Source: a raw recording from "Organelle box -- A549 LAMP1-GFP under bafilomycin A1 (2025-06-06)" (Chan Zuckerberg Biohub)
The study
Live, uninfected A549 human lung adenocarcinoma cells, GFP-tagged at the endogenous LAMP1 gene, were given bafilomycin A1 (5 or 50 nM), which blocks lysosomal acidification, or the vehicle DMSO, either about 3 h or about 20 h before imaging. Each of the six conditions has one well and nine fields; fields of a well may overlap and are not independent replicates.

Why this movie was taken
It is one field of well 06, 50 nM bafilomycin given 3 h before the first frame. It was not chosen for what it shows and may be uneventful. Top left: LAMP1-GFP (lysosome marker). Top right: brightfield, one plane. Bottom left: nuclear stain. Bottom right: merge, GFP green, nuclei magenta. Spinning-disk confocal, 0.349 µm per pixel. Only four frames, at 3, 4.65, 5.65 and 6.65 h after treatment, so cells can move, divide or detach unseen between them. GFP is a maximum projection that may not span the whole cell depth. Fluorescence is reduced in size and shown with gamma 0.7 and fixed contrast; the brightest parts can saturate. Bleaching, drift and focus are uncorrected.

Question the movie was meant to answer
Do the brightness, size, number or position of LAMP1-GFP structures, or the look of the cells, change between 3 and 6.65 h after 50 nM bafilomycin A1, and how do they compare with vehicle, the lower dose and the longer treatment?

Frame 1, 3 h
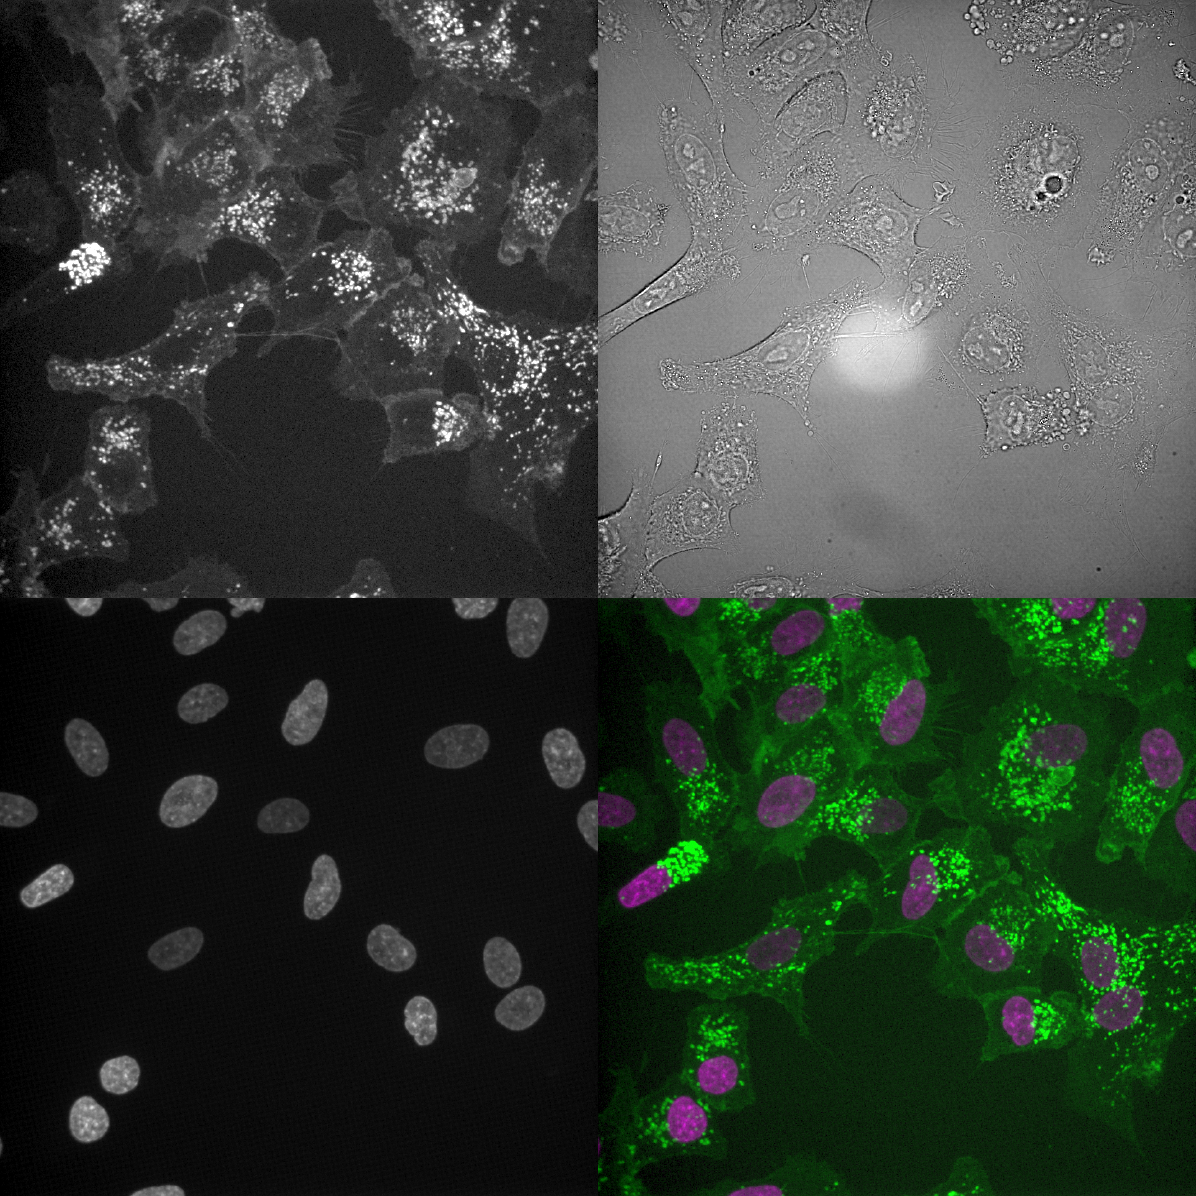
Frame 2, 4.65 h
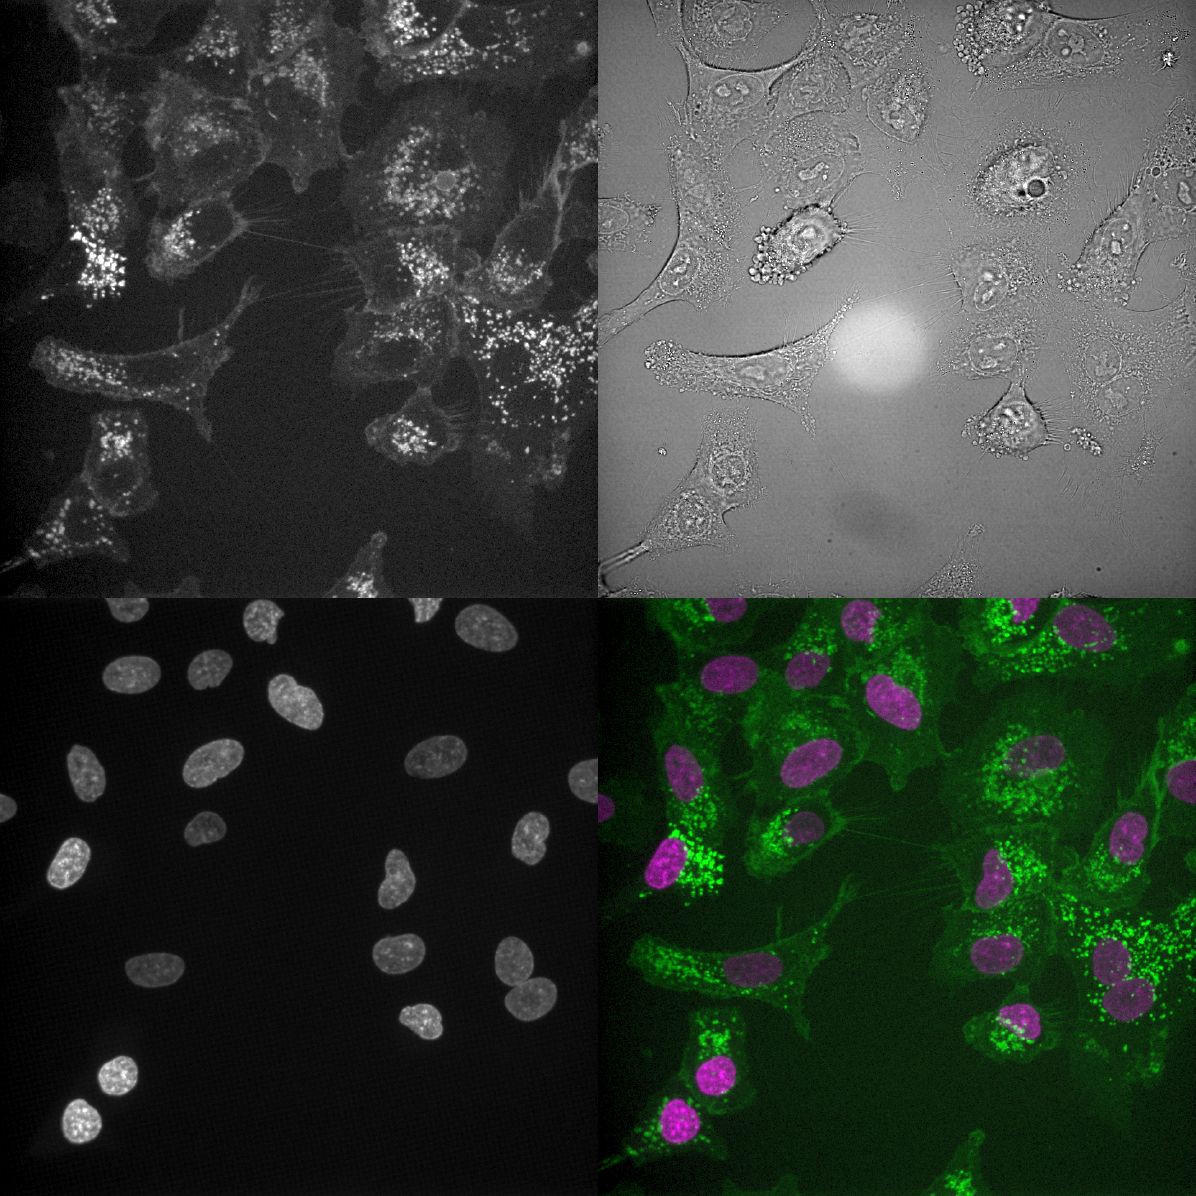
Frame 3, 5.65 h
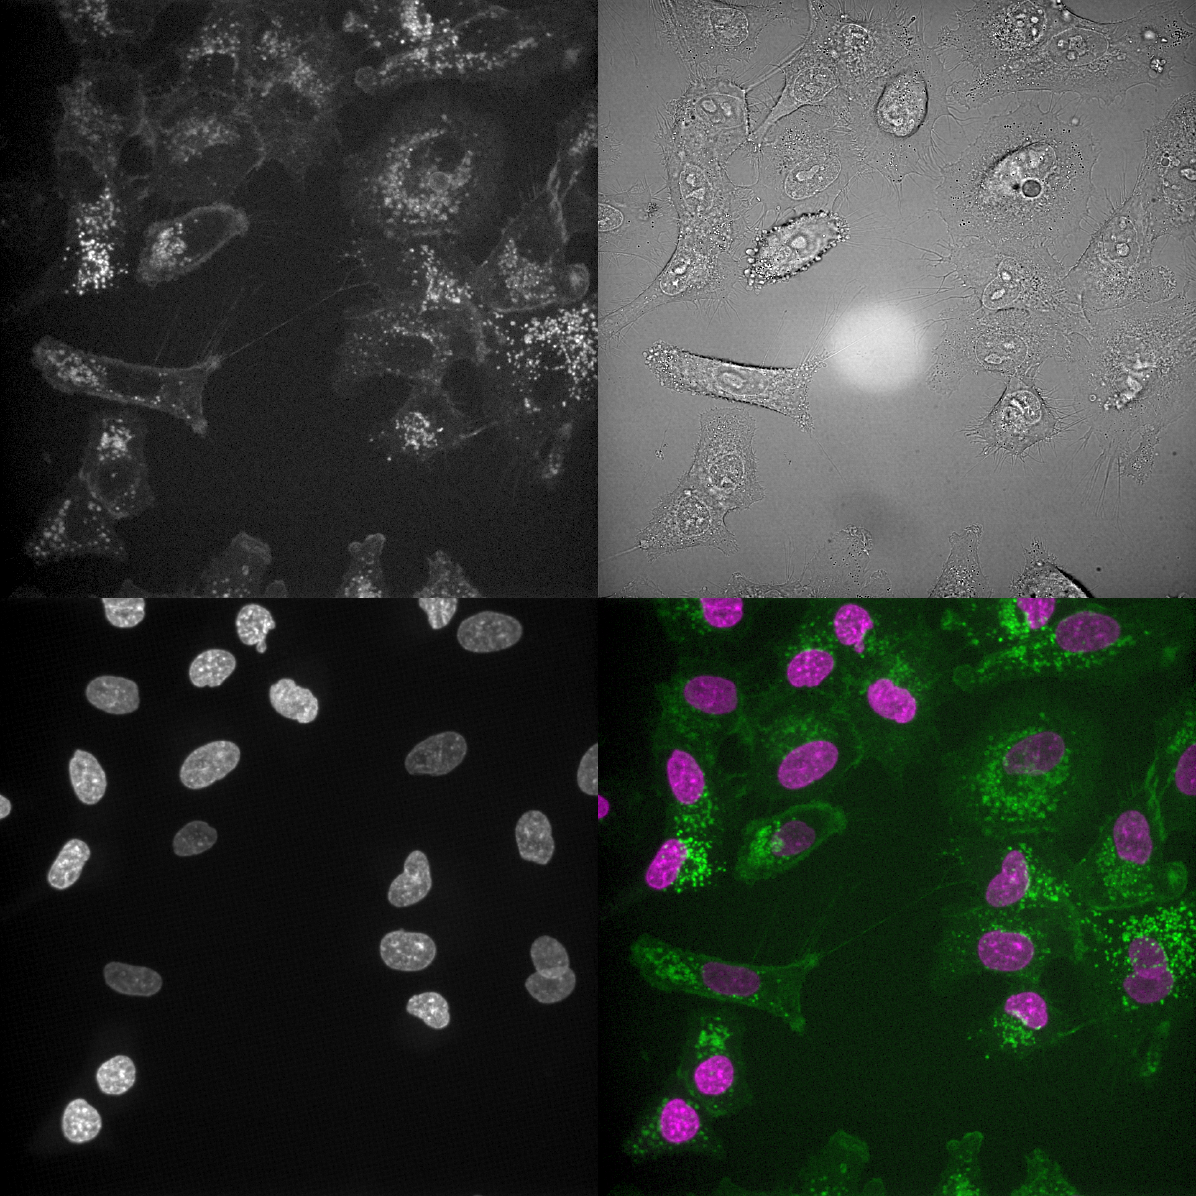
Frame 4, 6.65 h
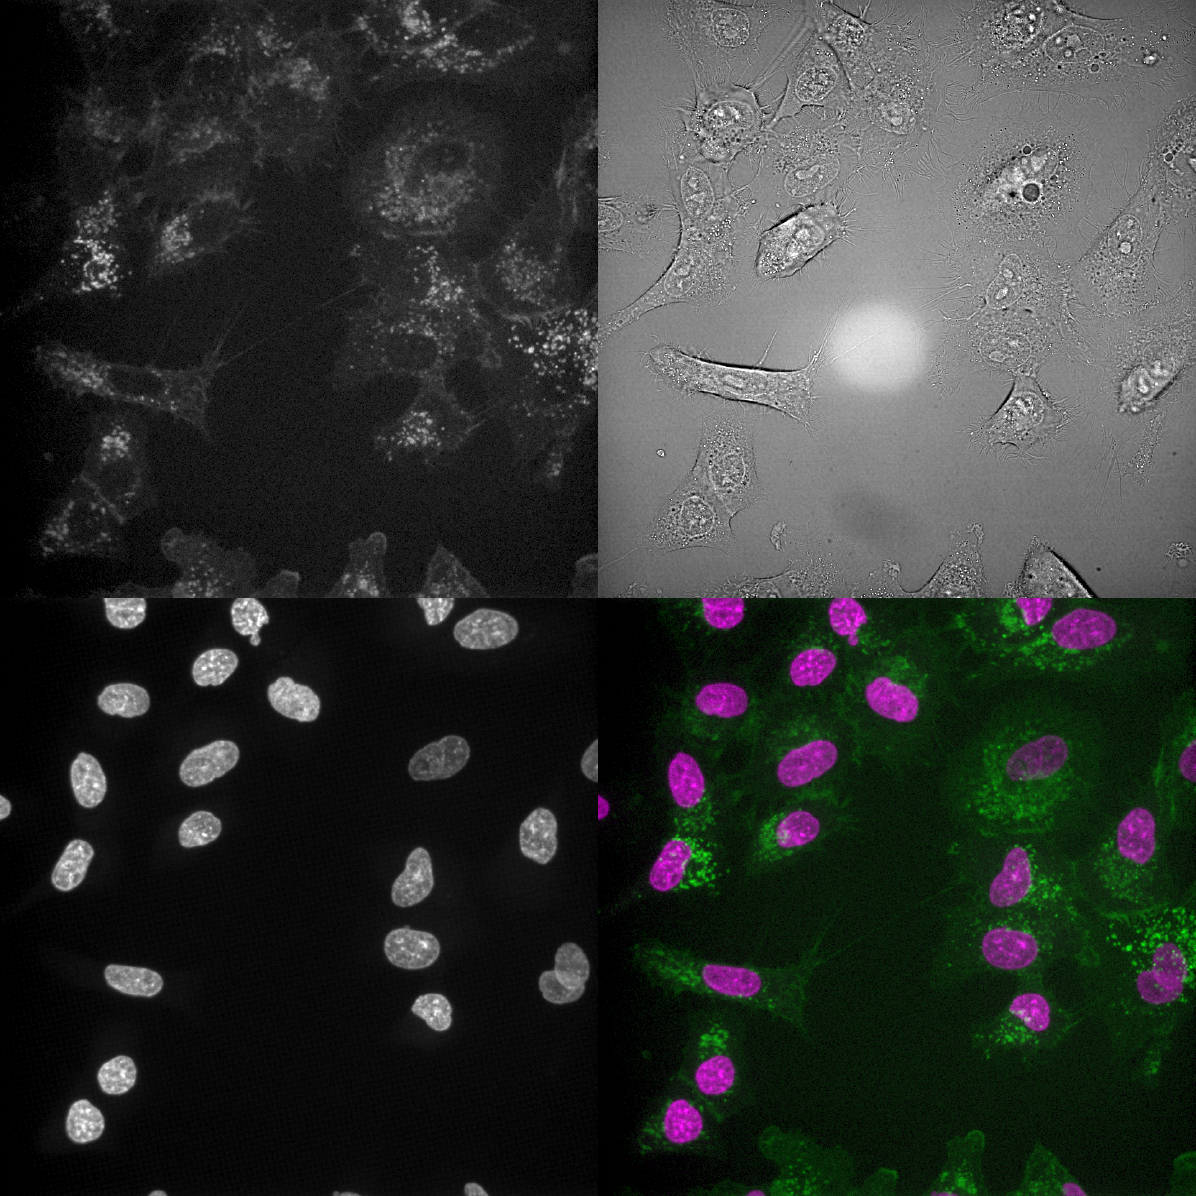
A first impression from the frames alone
Nuclear dye rises in steps, at different hours in different cells. The frames show that the oval and elongated cells keep dim nuclei until 5.65 h, then brighten about 2.6-fold by 6.65 h (earlier measurement). At least one upper nucleus makes its jump between 4.65 and 5.65 h, and the broad cell stays dim throughout. The oval and elongated nuclei do not shrink clearly over the hour of the jump, so chromatin compaction alone is an unlikely cause. Dye in a live cell depends on entry, efflux and binding (established). A step suggests that efflux falls or permeability rises at a cell-specific moment (inference). Vehicle nuclei also brighten unevenly, though less steeply, so the drug may only modify this behaviour.

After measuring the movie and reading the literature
Nuclear dye jumps cell by cell, vehicle included
In 6 of 17 cells followed in this movie the nucleus took up most of its extra DNA dye within a single one-hour interval, at different times in different cells, but vehicle-treated cells show similar rises in at least as large a share, so the drug is not needed and the cause is untested.

What is missing comes first. Deciding why the dye rises needs an unilluminated field, an efflux blocker, a non-permeant dye and frequent sampling; none exists here. The fate test I could run did not support damage: in DMSO 20 h a nucleus's rise did not predict its cell's later brightfield contrast, a proxy for rounding (rho 0.16, n=19), nor did it in any other movie.

The abrupt rise is seen, but in a minority. Of 17 nuclei followed through frames 2-4, 6 made one clear step, 2 rose in both intervals and 9 met no criterion. The oval and elongated cells stayed near 0.1 for 2.65 h, then reached 0.43 and 0.41 by 6.65 h, with integrated rises of 3.2- and 2.75-fold confirmed by a fixed aperture. An upper and a left nucleus jumped an hour earlier; the broad cell crept from 0.10 to 0.16. Area barely changed, saturation was slight and background did not rise. Haze fills the elongated cell in its jump frame. An unspecified projection or plane could distort signal, but hardly triple one nucleus at near-constant area and leave its neighbours unchanged.

The comparison with vehicle was wrong. One-step rises occurred in 10 of 19 DMSO 3 h nuclei, 11 of 20 at 5 nM and 6 of 32 at 50 nM 20 h; 15 of 20 nuclei in DMSO 20 h rose over 1.6-fold in frames 1-2. Bafilomycin is not required.

The preferred explanation, about 60%, is that entry and efflux shift in each cell at its own time. Stress from light and dye as trigger, about 40%, is circumstantial: LAMP1-GFP fell 42-52% in all six movies, which bleaching could cause, and most DMSO 20 h cells rounded after their nuclei brightened. Against it, rise was not consistently coupled to GFP loss and most main-movie jumpers stayed attached. I withdraw the idea of two dye states: one component fitted better in 22 of 24 movie-frames. Slow dye equilibration therefore remains a serious rival, at 25%. Rounding contributes in some movies, but the oval cell was contracted and still dim for an hour.

The nearest paper opened, PMC5113006, already shows that A549 cells differ dynamically in Hoechst retention through ABCG2. What remains is following the asynchronous rise within attached cells: a new case of a known kind. A delay by 50 nM bafilomycin, 18 of 66 one-step nuclei against 10 of 19 in DMSO 3 h, rests on one well per condition; I give it 10%.

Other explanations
1. Slow equilibration of recently added dye with uneven efflux, no switch or damage: about 25%. For: rises in all six conditions; no bimodality in 22 of 24 movie-frames. Against: oval and elongated cells nearly flat for 2.65 h, then about x3 in an hour. Time of dye addition unknown.
2. Compaction or rounding as sole cause: about 7%. For: smaller nuclei brighter in main frame 4 (rho -0.74); rise accompanies higher brightfield contrast in 50 nM 20 h frames 3-4 (rho 0.63, p<0.001) and tends to in field B (0.45, p=0.056) and 5 nM (0.39, p=0.065), but not in main (0.34, p=0.18). Against: integrated signal triples; the oval cell is contracted and thick-edged at 4.65 h while still dim.
3. Focus, projection or display: about 5%. Rising nuclei did not gain relative edge sharpness in main (rho -0.23 and -0.60). The record does not say whether the nuclear panel is a projection or one plane; a stack missing part of a nucleus could alter its signal, but x3 at near-constant area with neighbours unchanged is unlikely.
4. Dye released from lysosomes: about 2%. No nuclear-channel puncta seen in main.
5. Bafilomycin as the necessary cause: about 1%. DMSO 3 h has 10 of 19 one-step nuclei.
Position: main frame 4 and DMSO 20 h frame 2 nuclei are brighter at left (rho -0.73, -0.72); DMSO 20 h frame 3 also (-0.54). GFP background is lower at left in every movie, but the nuclear trend is not significant in the other four, so uneven exposure is possible, not shown.

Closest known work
NEAREST: PMC5113006 (opened, passages). A549 cells differ in Hoechst 33342 retention through ABCG2; an initial 18% side population, dynamic membership and a kinetic single-cell model. Same cell line and dye-retention principle. Different: flow cytometry of 90-min staining, no individual cell followed over hours, no bafilomycin. Left as new: asynchronous late rises followed in individual attached A549 cells, with mechanism unknown.
PMC3206937 (opened, passages): ATP loss by glycolysis inhibition abolishes Hoechst exclusion in side-population cells; other lines, endpoint.
PMC6123973 (opened, passages): live Hoechst signal reaches saturation and fluctuates with efflux; dye and UV toxicity noted; no asynchronous jumps in passages read.
PMC11468280 (opened, passages): dose-dependent Hoechst effects and exposure limits in long imaging; at low dose its exposure caused no detected phototoxicity, so light damage is not inevitable.
PMC3599614 (opened, passages): Hoechst-treated neurons viable for at least 6 h, which also speaks against inevitable damage.
PMC2247179 (abstract only): Hoechst uptake as a measure of drug resistance in lung cancer lines.

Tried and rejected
Two-state (low/high) filling: withdrawn. One component preferred in 22 of 24 movie-frames; two only in 50 nM 20 h frame 4 (BIC gain 22.3) and marginally field B frame 4 (0.4). The pooled 561 nucleus measurements favour two components, but mix times, conditions and repeated cells.
Rise predicts later rounding: not found in any movie. In DMSO 20 h my rounding cut-off classed all 22 cells as round, so it gave no survivor comparison; only the correlation is usable.
Jump coupled to per-cell GFP loss: inconsistent (main rho -0.43 and 0.22; some other intervals negative). Radial illumination: no significant trend. Successive rises are uncorrelated (main rho 0.05), which does not separate steps from ramps.
Automatic frame 1-2 linking mislinked several main cells, so main conclusions rest on frames 2-4 and hand-checked cells; frame 1-2 counts elsewhere were not all hand-checked. A check gave no output. Searches for bafilomycin with Hoechst efflux and for light-induced dye entry gave no direct match.

